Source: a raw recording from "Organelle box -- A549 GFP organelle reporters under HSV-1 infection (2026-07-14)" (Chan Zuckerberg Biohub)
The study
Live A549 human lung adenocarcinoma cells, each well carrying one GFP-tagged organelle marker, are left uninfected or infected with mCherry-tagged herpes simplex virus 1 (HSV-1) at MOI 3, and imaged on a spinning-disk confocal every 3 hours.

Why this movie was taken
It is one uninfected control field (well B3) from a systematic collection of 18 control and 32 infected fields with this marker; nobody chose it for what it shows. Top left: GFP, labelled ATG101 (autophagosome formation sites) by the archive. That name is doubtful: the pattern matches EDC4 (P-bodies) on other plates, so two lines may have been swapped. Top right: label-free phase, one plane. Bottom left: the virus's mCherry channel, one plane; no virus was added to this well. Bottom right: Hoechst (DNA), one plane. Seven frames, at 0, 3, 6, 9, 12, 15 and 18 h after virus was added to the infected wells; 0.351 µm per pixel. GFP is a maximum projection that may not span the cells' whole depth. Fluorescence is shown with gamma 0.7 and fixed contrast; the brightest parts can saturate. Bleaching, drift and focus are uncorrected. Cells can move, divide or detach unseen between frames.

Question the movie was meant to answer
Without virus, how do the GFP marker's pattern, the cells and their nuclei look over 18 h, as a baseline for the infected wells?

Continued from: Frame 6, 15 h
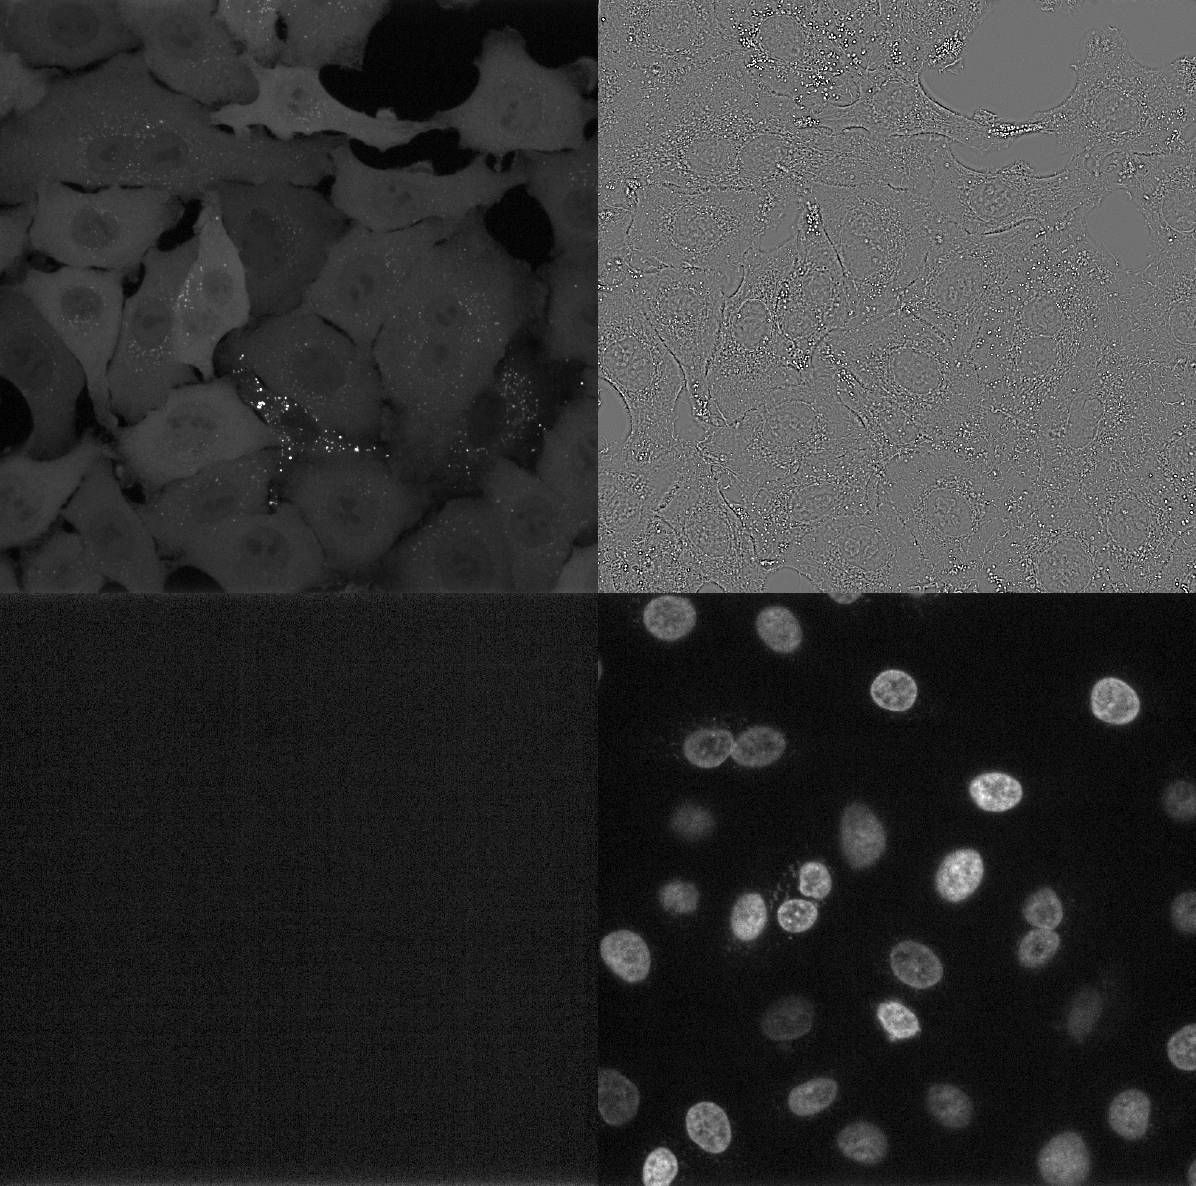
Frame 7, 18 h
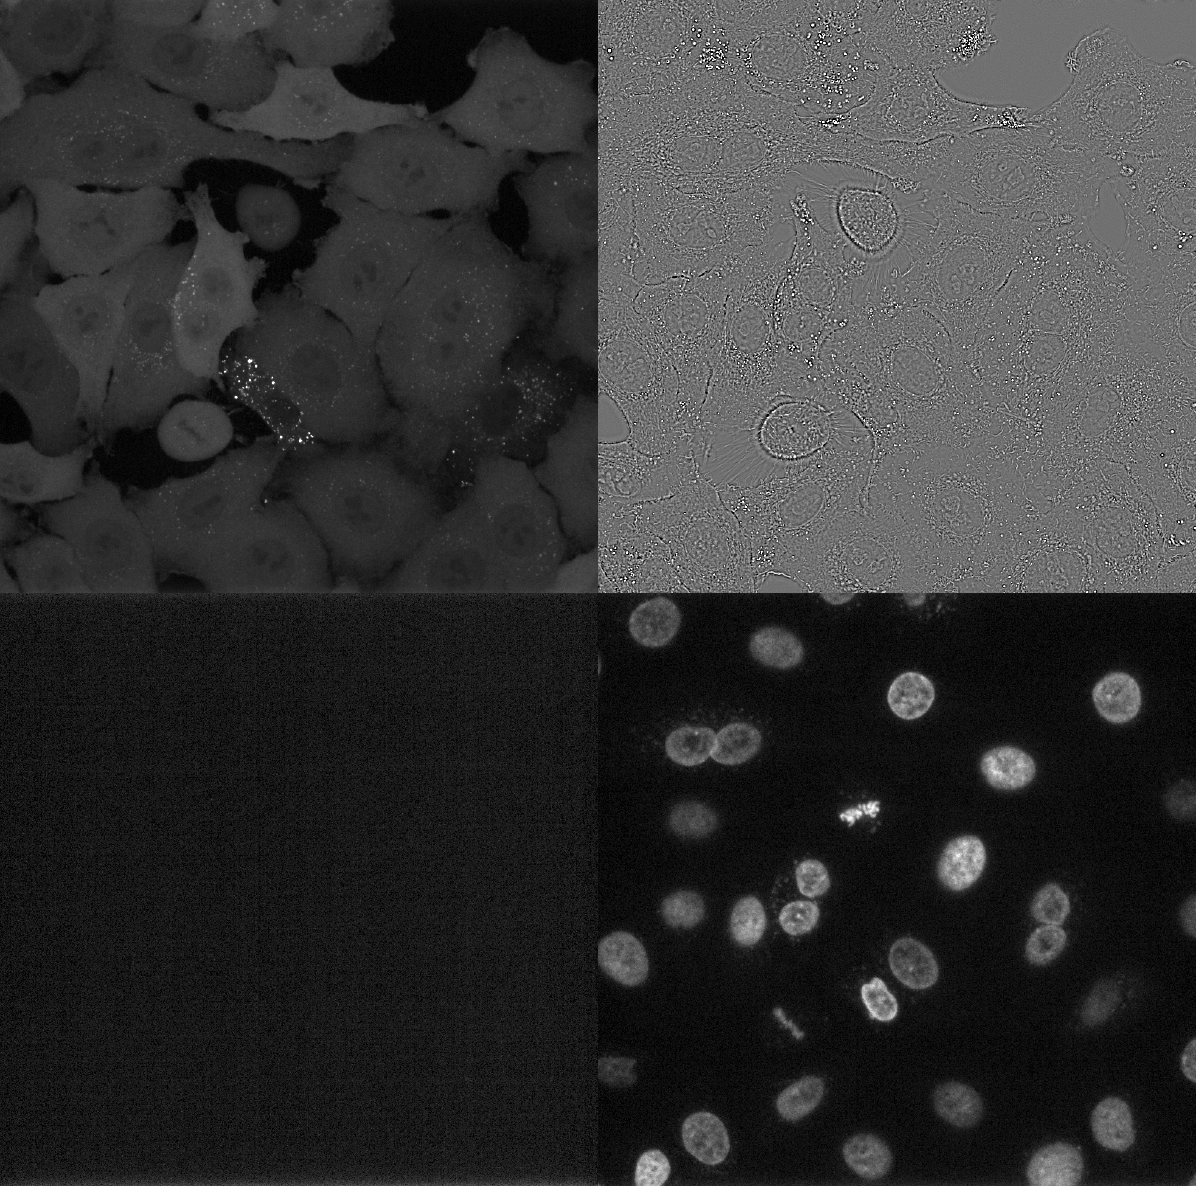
Two more uninfected cells have entered mitosis, so the population is still cycling at 18 h. The cell above the once-rounded binucleate cell and the one left of the large-puncta cell had large, dim, flat nuclei at 15 h. Both have now rounded up, leaving fine retraction fibres attached to the dish, and their withdrawal has reopened space in the sheet. The lower cell's chromosomes form a thin metaphase plate; the upper cell's form a broader, ragged bar, probably late prometaphase. GFP is mostly diffuse in both, consistent with mitotic loss of puncta but not diagnostic of the marker.

The first large-puncta cell has withdrawn its long extensions and gathered its puncta near a notched nucleus that is no smaller or brighter than at 15 h. That is contraction or deformation, perhaps as the neighbour beside it rounded up; nothing yet shows death. The once-rounded cell stays spread with two nuclei.

At the upper right, a broadening cell has closed the enclosed gap. Small puncta persist in many interphase cells, though far fewer stand out than at 0 h, and mCherry stays at background: the baseline is migration and division, without clear death.

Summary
A549 cells crawl, spread and divide; as new cells arise and flatten, they fill the gaps between neighbours, raising cover from about 55% to 90%. The GFP marker is split between a diffuse cytoplasmic pool and puncta, either P-bodies or autophagosome formation sites. From 0 to 6 h, the cells migrated and spread without a visible division, and clear small puncta thinned out several-fold while the diffuse pool dimmed only slightly. A cell that was round at 0 h had reattached by 9 h and stayed spread with two nuclei to 18 h.

Proliferation became evident from 9 h: two nuclei had been replaced by daughter pairs, and a third cell was in metaphase. That cell had left mitosis by 12 h, and another large cell had divided by 15 h. At 18 h two more cells had rounded up on retraction fibres with condensed chromosomes. Their GFP was mostly diffuse, while many interphase cells kept small puncta. Two cells carried unusually large puncta throughout. No death was clear, and mCherry stayed at background.

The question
Partly. Without virus, most cells kept small puncta over a diffuse pool, flattened into a nearly closed sheet and held smooth, textured, mostly oval nuclei (0, 6, 15 and 18 h). Mitosis is part of the baseline: rounding, condensed DNA and diffuse GFP (9 and 18 h) should not be mistaken for infection. Nor should large puncta or notched nuclei alone.

Early puncta loss is also part of the baseline. Most of it came by 6 h, while the diffuse pool stayed level from 3 to 18 h, so steady bleaching does not explain it; focus and dilution by spreading may contribute. Two other uninfected fields, one in another well, also lost bright puncta sharply by 3 h, so an early fall in infected wells is not by itself a viral effect. This movie cannot identify the marker, and a single field with 3 h gaps cannot establish rates of division or death.

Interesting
1. Three probable binucleate cells, including the once-rounded one, kept paired nuclei without dividing. Binucleation is likely, perhaps from failed cytokinesis, but only about six of some 30 cells divided or entered mitosis, so three that did not are no evidence of arrest. Whether failed cytokinesis arrests cells is itself disputed (in fibroblasts it need not: PMC554097). A membrane dye, FUCCI reporter and longer imaging would test it.

2. Two cells kept large, bright puncta over dim cytosol for 18 h, and one repeatedly contracted and stretched. Neither of two other uninfected fields kept puncta this bright in such numbers. The marker may have condensed from the diffuse pool, or the puncta may be autofluorescent lysosomes. Persistence is certain, cause unknown. Untagged controls, LysoTracker, FRAP, and DCP1A or ATG13 co-staining would separate these and help identify the marker.

3. Ordinary cells lost most of their clear puncta in the first hours. Plating, medium change or handling may have induced puncta that dissolved as the cells recovered; this is a guess. It is not a general pause in growth: this field showed no mitosis through 6 h, but two other uninfected fields held mitotic cells already at 0 h. Imaging from before handling, with full-depth stacks and short intervals, would test it.

